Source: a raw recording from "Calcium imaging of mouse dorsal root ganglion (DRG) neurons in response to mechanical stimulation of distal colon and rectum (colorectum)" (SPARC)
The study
The authors image mouse dorsal root ganglia (DRG) still connected to the colorectum ex vivo, to characterise how colorectal afferents respond to mechanical and chemical stimuli and where these neurons lie.

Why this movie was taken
It is one of many recordings, across animals, ganglia and stimuli, made to find neurons serving the colorectum; it was not chosen for what it shows. It films the T12 DRG of a female mouse, 16.7 weeks, saline group. VGLUT2 sensory neurons express GCaMP6f (brighter when calcium rises); widefield. The stimulus, read from the file name, is probably graded distension (15 to 60 mmHg); onset times are not recorded. Only a small share of a ganglion's neurons serve the colon. Top panel: fluorescence as deposited, reduced in size. Bottom panel: same field, aligned, each spot's rise over its baseline relative to its surroundings (black none, white 4%), lightly smoothed in space and time. It hides whole-field changes; focus shifts, movement or debris can also light it up, and rings or crescents are probably dust. 175 frames, 0 to 34.8 s, one in 12 of 2100 kept, so brief events can be missed. Scale not recorded; the record's frame rate does not fit this file.

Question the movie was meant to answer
Do any neurons in this ganglion change their calcium signal during the recording, and if so which, when and for how long?

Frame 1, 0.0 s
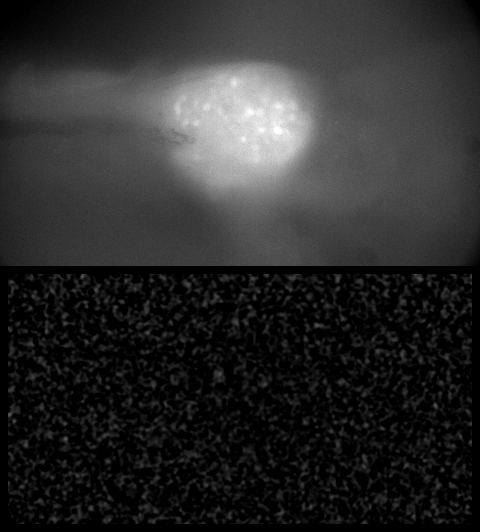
The T12 ganglion is at or near rest, with no neuron clearly raising its calcium. It holds the cell bodies of sensory neurons, each with one axon branch running to the periphery and another to the spinal cord. The ganglion is the bright oval, joined to a paler nerve or root trunk on one side; a dimmer strand leaves its lower edge.

Thoracolumbar afferents reach the colorectum by the splanchnic route. In such neurons, stretch of the gut wall opens mechanically gated channels in the endings, and spikes travel inward. When spikes invade the soma, voltage-gated calcium channels open and GCaMP6f brightens, then fades over a second or so as calcium is cleared. Distension, if that is the stimulus, would test which few cells are wired to the colon.

A few dozen somata stand out against a diffuse glow from deeper, out-of-focus cells and axons. Their brightness probably reflects differing GCaMP6f expression, depth and resting calcium, so it does not show firing. The change map is almost uniform noise, inside and outside the ganglion. One faint patch, over the part of the ganglion nearer the trunk, sits barely above it; it could be a neuron with slightly raised calcium, or chance, and needs later frames to decide.

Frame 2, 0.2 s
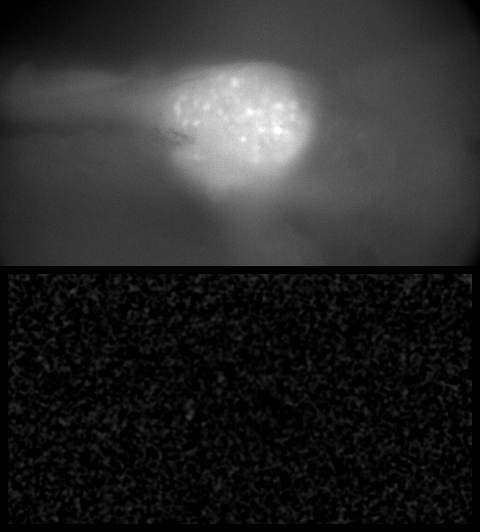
The ganglion is still essentially at rest. No soma visibly brightens in the fluorescence, and most of the change map stays within noise, as expected if few or no neurons are firing or if any stimulus has yet to begin.

The faint patch noted earlier, in the part of the ganglion nearer the trunk, is still there but weaker. A calcium signal fading after a spike or two would look like this, but so would chance, so it does not yet count as a response.

A second faint, elongated patch now appears at the trunk-side margin, below the first. It could be a small calcium rise in a neuron there, but it lies beside the dark streaks on the ganglion's edge, where a slight tissue shift would also give a false rise. A neuron driven by gut stretch would be expected to brighten well above this level and hold a compact, soma-shaped signal over several frames; neither patch does so yet.

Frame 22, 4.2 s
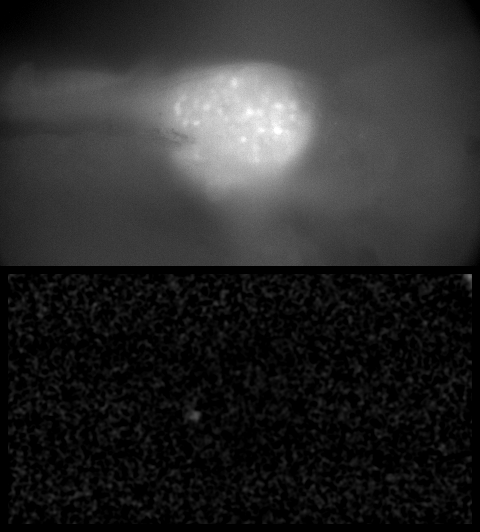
The ganglion remains mostly quiet, but one compact spot at its trunk-side margin now rises above the noise, and it is probably a neuron's calcium rise. It sits at the inner edge of the elongated patch noted at 0.2 s. Fluorescence there is at baseline until about 3.6 s, then climbs by roughly 1% to 4.2 s. A neuron firing a short burst could do this, since calcium enters the soma within milliseconds and GCaMP6f follows in a fraction of a second.

Movement is a weaker explanation. The ganglion holds its position through this interval, the dark streaks beside the spot are unchanged, and a shift large enough to see would alter this point by only a fraction of the rise. In other recordings of this same ganglion, including one at another focal depth, the same place brightens by 7 to 10%, which also points to a resident cell. Whether it serves the colon is unknown.

The fainter patch seen at the start is no longer distinct. No group of neurons is recruited.

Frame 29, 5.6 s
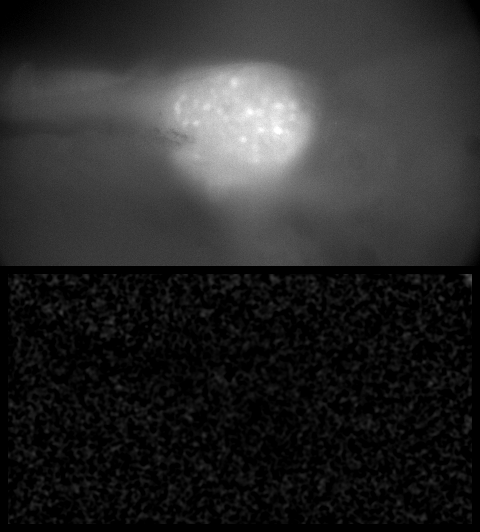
The ganglion has returned to rest: the one candidate neuron, at the trunk-side margin, has let its signal fade, and no other has clearly taken its place. The spot held until about 4.4 s, dimmed in place through 4.8 s and was lost in the noise by 5.6 s. A sensory neuron that fired a brief burst would produce this, because calcium is pumped out of the soma and GCaMP6f then releases its bound calcium, over roughly a second.

The ganglion did not move while the spot faded and the streaks kept their outline, so the rise and decay in place fit a small calcium transient better than a tissue shift. With a peak near 1%, spikes are inferred rather than seen. At 4.8 s the patch noted at the start, among the somata nearer the trunk, flickers again near the noise level, too weakly to call a response. There is no sustained firing of the kind a held distension might evoke.

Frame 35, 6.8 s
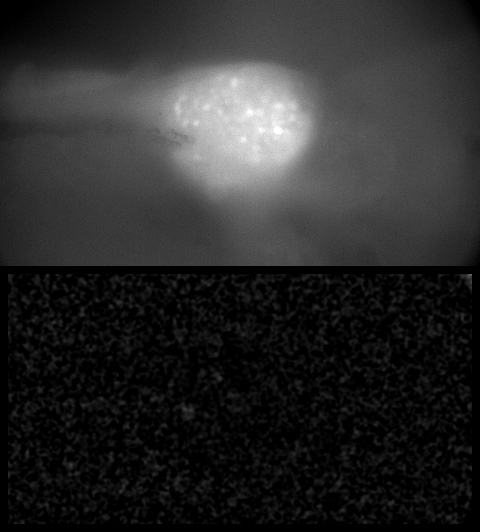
The ganglion is displaced slightly and stays displaced, which probably marks the first distension step; no neuron clearly fires. Between 5.8 and 6.2 s the change map brightens along the trunk's upper edge above a dark band reaching the ganglion, a pattern that follows the tissue's outline, and fluorescence dips briefly by about 1% across the whole ganglion. Other distension recordings in this dataset begin to move at about this time, as expected if filling the gut tugs on the attached nerve. With onset times unrecorded, this timing is an inference.

A broad, weak signal then appears at the trunk-side margin by 6.4 s, is clearest near 6.6 s and is slightly dimmer at 6.8 s. It lies on the streak side of the compact spot seen at 4.2 s, and the compact spot itself stays at baseline. That edge is sensitive to small shifts, so movement explains this signal better than a neuron.

A smaller spot inside the ganglion, nearer the trunk, appears at 6.6 s and persists faintly. It lies among somata, so a small calcium rise is possible, but it is barely above noise.

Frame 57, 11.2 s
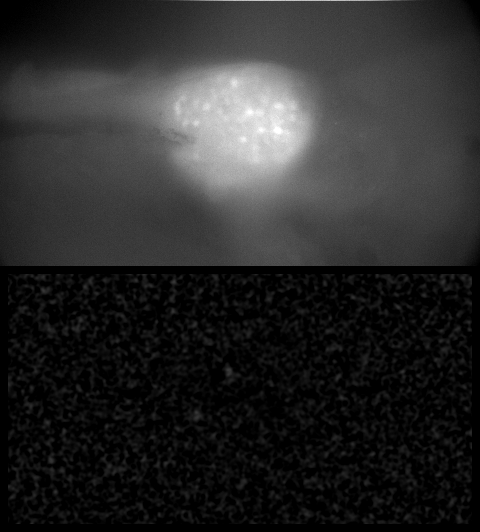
The ganglion stays mostly at rest, while a probable neuron at its trunk-side margin raises its calcium twice more. The compact spot seen at 4.2 s is back at baseline by 8.0 s, rises about 1% by 9.2 s, fades by 10.0 s, then rises again from about 10.6 s and is still up at 11.2 s. Repeated rise and decay in one place fit a cell firing intermittent short bursts. The broader glow beside it, on the streak side, makes the combined signal appear to change shape; that glow is more sensitive to shifts and may be a deeper cell or slight movement. The thin slanted form at 10.4 s comes just before the ganglion slips back toward its resting position, probably as the first distension step ends.

The first of these rises falls late in that step, the second near its end, and the spot had already flashed before it, so no link to pressure is evident.

At 11.2 s a faint compact spot appears among the somata, away from the streaks. It is not quite where the small inner spot lay at 6.8 s, so it need not be the same cell. It must persist and fade in place to count. No group of neurons is recruited.

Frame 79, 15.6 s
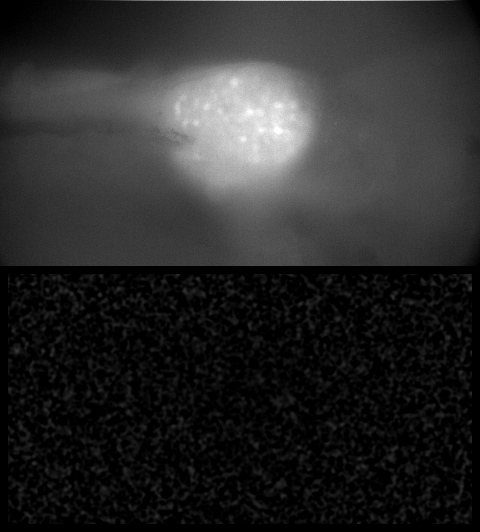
The ganglion ends this interval at rest, after weak signals came and went in two places. The spot at the trunk-side margin faded by about 12.0 s, left only the broader glow beside it at 12.6 s, rose again by roughly 1% at 14.0 to 14.4 s and was nearly gone by 14.8 s. The tissue did not rock with it, so a neuron firing intermittent short bursts remains the better explanation.

The spot among the somata at 11.2 s also vanished by 12.0 s, then returned to the same place at 14.2 s alongside the marginal spot. Two neurons sharing an input could pair like this, but with so few events coincidence is as likely, and each rise is only about 1%.

Other distension recordings in this dataset show a second displacement from about 12.5 s; here it is too small to make out. If a second pressure step is being held, neither signal follows it with sustained firing. By 15.6 s there is only a faint, diffuse patch among the somata farther from the trunk, too weak to call a response.

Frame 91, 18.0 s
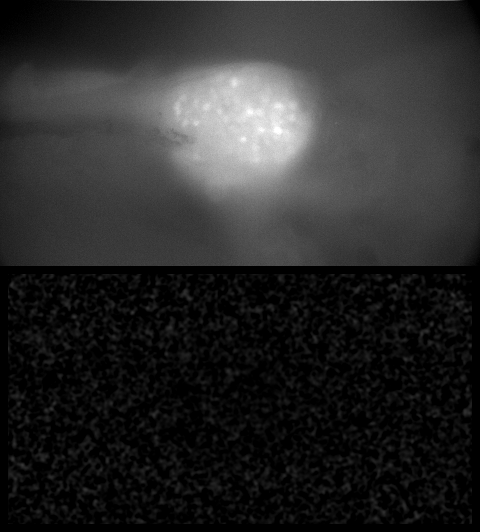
The ganglion stays at rest from 15.6 to 18.0 s, with no neuron showing a detectable calcium rise. The faint patch among the somata farther from the trunk is not sustained, so it was probably chance. The cell at the trunk-side margin also stays quiet, and its fluorescence sits slightly below its usual level near 16.8 s, as expected of a neuron between bursts that has cleared its calcium.

The change map is slightly darker over the ganglion than around it, probably because its bright somata give proportionally less noise. A rise of a few percent in one in-focus soma should therefore have shown. Judging from the displacement in other distension recordings, a second pressure step was probably being held until about 17 s. If so, none of the cells in focus answered it strongly, either because the pressure was below their threshold or because they do not serve the stretched gut. Single spikes, deep neurons, or a slow rise shared by the whole ganglion could still be missed.

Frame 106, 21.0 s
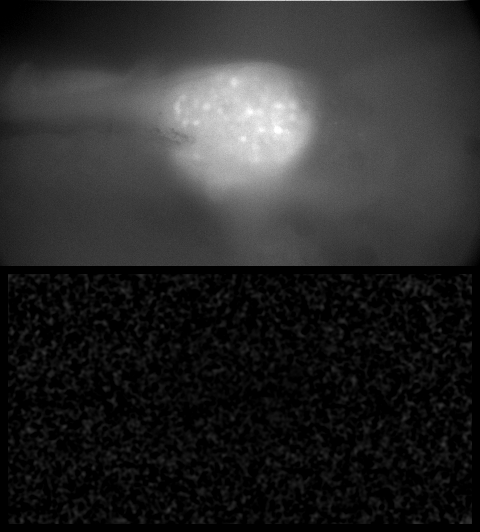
The ganglion shifts by a small fraction of a soma's width at about 19.0 s and stays displaced to 21.0 s, probably because a third distension step is pulling on the nerve; no neuron answers it visibly. Other distension recordings in this dataset move at nearly the same moment, whereas shear recordings of this ganglion do not, so the shift is probably tied to the pressure.

No soma brightens, and the change map over the ganglion never rises above its flicker. The trunk-side margin has been quiet for about six seconds, much longer than the gaps between its earlier appearances. It stays quiet even as the tissue moves, so a shift of this size and direction does not light that spot, which supports reading its earlier flashes as calcium.

If distension is being held, no neuron in focus is answering with sustained firing strong enough to raise its somatic calcium visibly. High-threshold afferents might not yet be engaged, and only a few cells here would be expected to serve the colon.

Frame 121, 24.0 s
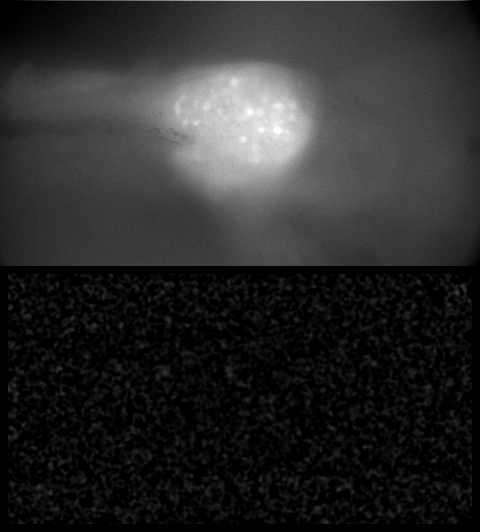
The ganglion stays slightly displaced until about 23.6 s, then slips back, probably as a third distension step ends; during it one cell may have given a brief response. A compact spot appears at about 22.2 s among the somata farther from the trunk, rises by roughly 1% and is lost after 22.8 s. It lasts several frames and stays in place, and the same place brightens weakly in a shear recording of this ganglion, so a neuron firing a few spikes is more likely than chance. It comes about three seconds into the step, so a direct response to pressure is possible but unproven.

At 24.0 s two weak patches, one where the trunk meets the ganglion and one among the somata nearer it, are barely above the flicker. The second lies where a spot showed at 11.2 and 14.2 s. The streak-side margin shows no clear rise through both the displacement and the return. Nothing here suggests a group of colonic afferents being recruited, though deep cells or isolated spikes could still be missed.

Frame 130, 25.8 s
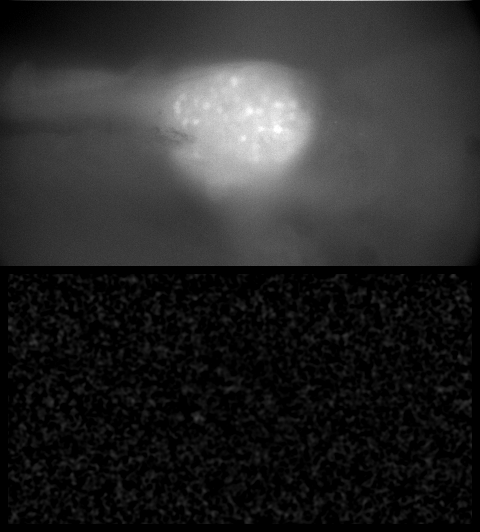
The probable neuron at the ganglion's trunk-side margin raises its calcium again after about ten quiet seconds, and the whole ganglion then makes its largest shift so far. The spot is barely visible at 24.8 s, firmer at 25.2 s, clearest near 25.6 s at a little over 1%, and slightly dimmer at 25.8 s. A neuron firing a short train could build calcium over this time; a single spike would brighten GCaMP6f faster, even allowing for the map's smoothing.

The ganglion moves only between 25.4 and 25.8 s, after the spot had begun to rise, so the movement did not start the signal. The shift is about three times that at 19 s and comes when other distension recordings in this dataset show their largest displacement. It therefore probably marks the last and strongest pressure step. Because the spot leads it, the spot is not a response to that step.

A second, elongated patch peaks among the somata near 25.2 s, where weak spots showed at 11.2, 14.2 and 24.0 s, and is nearly lost by 25.6 s. A weakly active cell could recur like this, but its shape is not clearly a soma's. No group of neurons is recruited.

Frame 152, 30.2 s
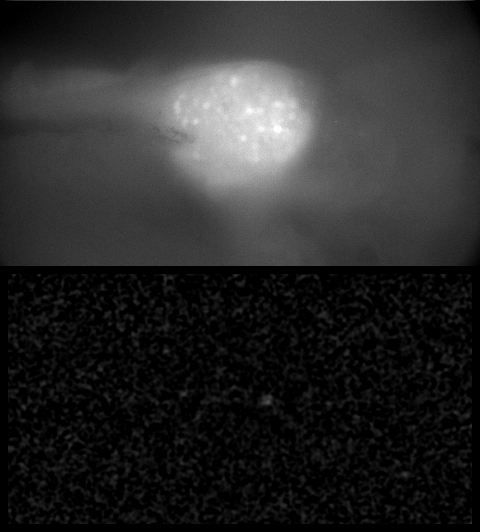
The ganglion stays displaced through 30.2 s, probably while the strongest distension step is held, and one neuron among the somata farther from the trunk may be raising its calcium. A compact spot appears faintly at 27.2 s, is clear by 28.8 s and reaches about 1% by 30.2 s, well away from the dark streaks. Continued low-rate firing could do this, because each spike adds calcium before the last is cleared. High-threshold afferents are common in the splanchnic supply, whereas stretch-sensitive muscular afferents are scarce there [PMC6288476], so a late recruit at high pressure is plausible.

Movement is a serious rival. The displacement grows over the same seconds, and the spot lies between bright somata, where an uncorrected shift of this size would give a false rise of similar strength.

Two weaker spots nearer the trunk accompany it from about 28.0 to 29.4 s, then fade. One touches the streaks, whose small position error grows during the displacement, so it is probably movement; the other lies at the inner place that flickered earlier. The streak-side signal of 25.6 s was gone by 26.6 s.

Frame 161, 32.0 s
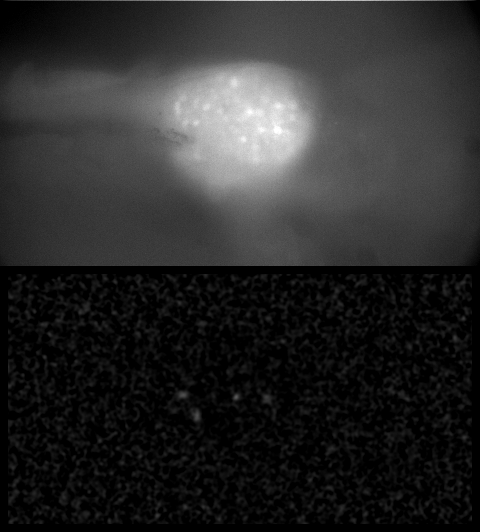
The ganglion has dropped back toward its resting position at about 30.4 s, probably as the last distension step ends, and four weak signals now show across it. Because they are seen after the tissue has settled, a held displacement cannot account for them, although slow focus drift still could. The far-side candidate is still in place about five seconds after it first appeared and has not fallen with the displacement, though it dims briefly near 31.6 s. That strengthens it somewhat as a calcium signal.

A new compact spot nearer the middle of the ganglion is present by 30.8 s and holds at about 1.5% through 32.0 s. Its small, steady shape fits a soma firing at a low rate, but a faint ring surrounded this place during the displacement, so dust on the optics is a rival.

Two more spots flank the dark streaks. The lower one is the recurring cell: it rises at 30.4 s, is lost from about 31.0 to 31.6 s, then returns. The upper one, already faint before the release, persists but changes shape. These rises follow the probable release of pressure, so they do not look like afferents recruited as pressure climbs.

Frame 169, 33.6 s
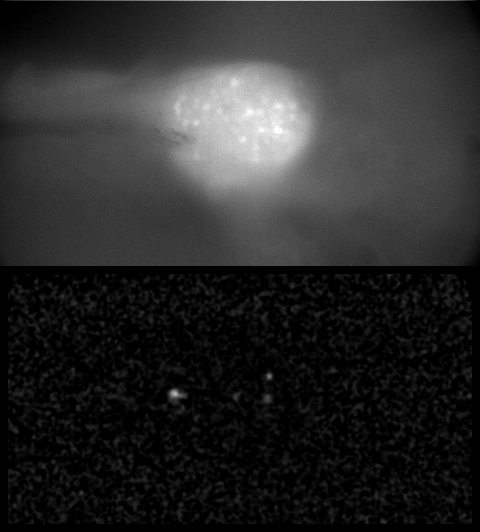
A cell at the trunk-side margin, just above the dark streaks, now starts a strong calcium rise, the clearest signal so far. It begins near 32.4 s and climbs to about 4 to 5% by 33.6 s, while the ganglion stays still. It does not drift in from the spot seen above the streaks at 32.0 s: that one fades in its own place as the new spot rises, about a soma's width nearer the trunk, and later forms its tail. A signal that grows in place, about as wide as nearby somata, fits a neuron filling with calcium. The same place brightens by about 10% in a shear recording of this ganglion. The recurring lower cell peaks at about 2.4% near 32.4 s and falls back by 33.4 s, like a brief burst.

Among the somata, the far-side candidate stays weak but in place, the middle spot fades by 33.6 s, and a new compact spot next to the far one is clear from about 33.2 s. Its small shape and quick onset fit a neuron starting to fire. Separate time courses in a stationary tissue favour individual cells over one common shift. These rises start two to three seconds after the last probable distension step ended, so they are not plain responses to held stretch.

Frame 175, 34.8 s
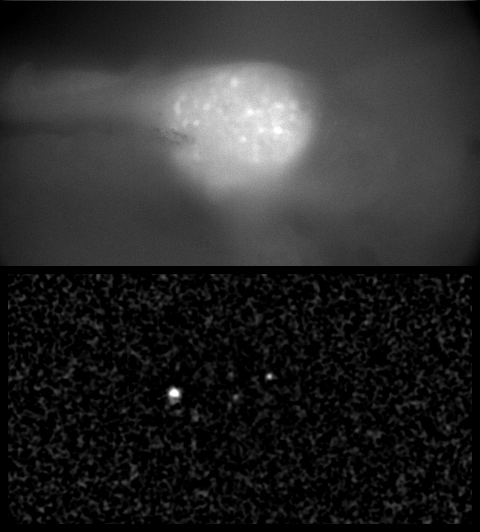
The ganglion ends the recording with at least two cells still raising their calcium, and the stronger one, above the dark streaks, is very probably a neuron. Its signal climbs steadily, loses its tail, and by 34.4 s is a round spot, about as wide as nearby somata, at the map's ceiling (4%). The true rise is larger, about 10% at its peak, though hard to see by eye against the ganglion's glow. The tissue is still and the streaks do not thin, so neither movement nor uncovering explains it. A lengthening spike train could build calcium this way; drifting debris is a weaker alternative, since the same place also brightens in another recording of this ganglion.

Among the somata, the newer far spot stays compact and in place from 33.2 s and keeps rising to about 3%, a good second candidate for sustained firing. Its older neighbour is weak in the last frame but has not clearly faded. The middle spot and the recurring cell below the streaks both return weakly from about 34.4 s.

Recording stops before any decay, so duration is unresolved. The strong rises began after the last probable distension step, so they could be delayed responses to its release or ongoing activity unrelated to the gut.

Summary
The T12 ganglion houses sensory neuron somata, some of which may serve the colorectum. In colonic afferents, gut stretch opens mechanically gated channels in the endings. Spikes that reach the soma let calcium in through voltage-gated channels, so GCaMP6f brightens, then fades as calcium is cleared.

Here the ganglion was mostly quiet. A compact spot at its trunk-side margin, below the dark streaks, rose by about 1% near 4.2, 9.2, 11 and 14.2 s, then near 25.6, 30.6 and 32.4 s (about 2.4%), and again at the end. From about 15 to 24 s only one brief spot, at 22.2 to 22.8 s, rose above noise.

The tissue also moved: slightly from about 6 s, more at 19.0 to 23.6 s, and most at 25.6 to 30.3 s. Other distension recordings in the dataset move at similar times and shear recordings of this ganglion do not, so these shifts probably mark pressure steps; the group's earlier work used five-second steps of 15, 30, 45 and 60 mmHg [PMC6513768].

A far-side spot built up from 27.2 s, during the last shift, and stayed at about 1%. A middle spot showed from 30.8 s. After the tissue settled, a cell above the streaks rose from 32.4 s to about 10%, and a second far spot from 33.2 s to about 3%.

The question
Yes, probably. The clearest neuron is the one above the streaks, from 32.4 s to the end at 34.8 s and still rising (best at 34.8 s). The recurring cell below the streaks changes briefly several times, each for about a second (best at 32.4 s). The second far spot (33.2 s to the end) is a good candidate. The older far spot (27.2 s to near the end), the middle spot (from 30.8 s, dimming at 33.6 s) and the brief 22.4 s spot are weaker. The frame at 18.0 s shows the quiet state. None follows the probable pressure steps clearly, so none can be called a distension-responsive colonic afferent, and brief or deep responses could be missed.

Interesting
1. The two strongest rises start two to three seconds after the last probable pressure step ends. They could be delayed responses to release or refilling of the gut, or activity unrelated to it. Confidence in a link is low. Repeat the distension with a logged pressure trace and sham runs, and label colonic neurons by retrograde tracing.

2. The cell below the streaks flashes irregularly, once before any probable step, and the same place reaches 7 to 10% in other recordings of this ganglion, under distension at another focal depth and under shear. I favour ongoing firing over movement, with moderate confidence. A calcium-insensitive reference dye would test movement; blocking spikes with tetrodotoxin would help, though some DRG sodium channels resist it.

3. The older far spot grew as the ganglion was displaced but did not fall when it returned. It could be a high-threshold afferent with lasting calcium, or slow focus drift between bright somata. Confidence is low. Measure unsmoothed traces from each soma at the full frame rate, with focus tracking.

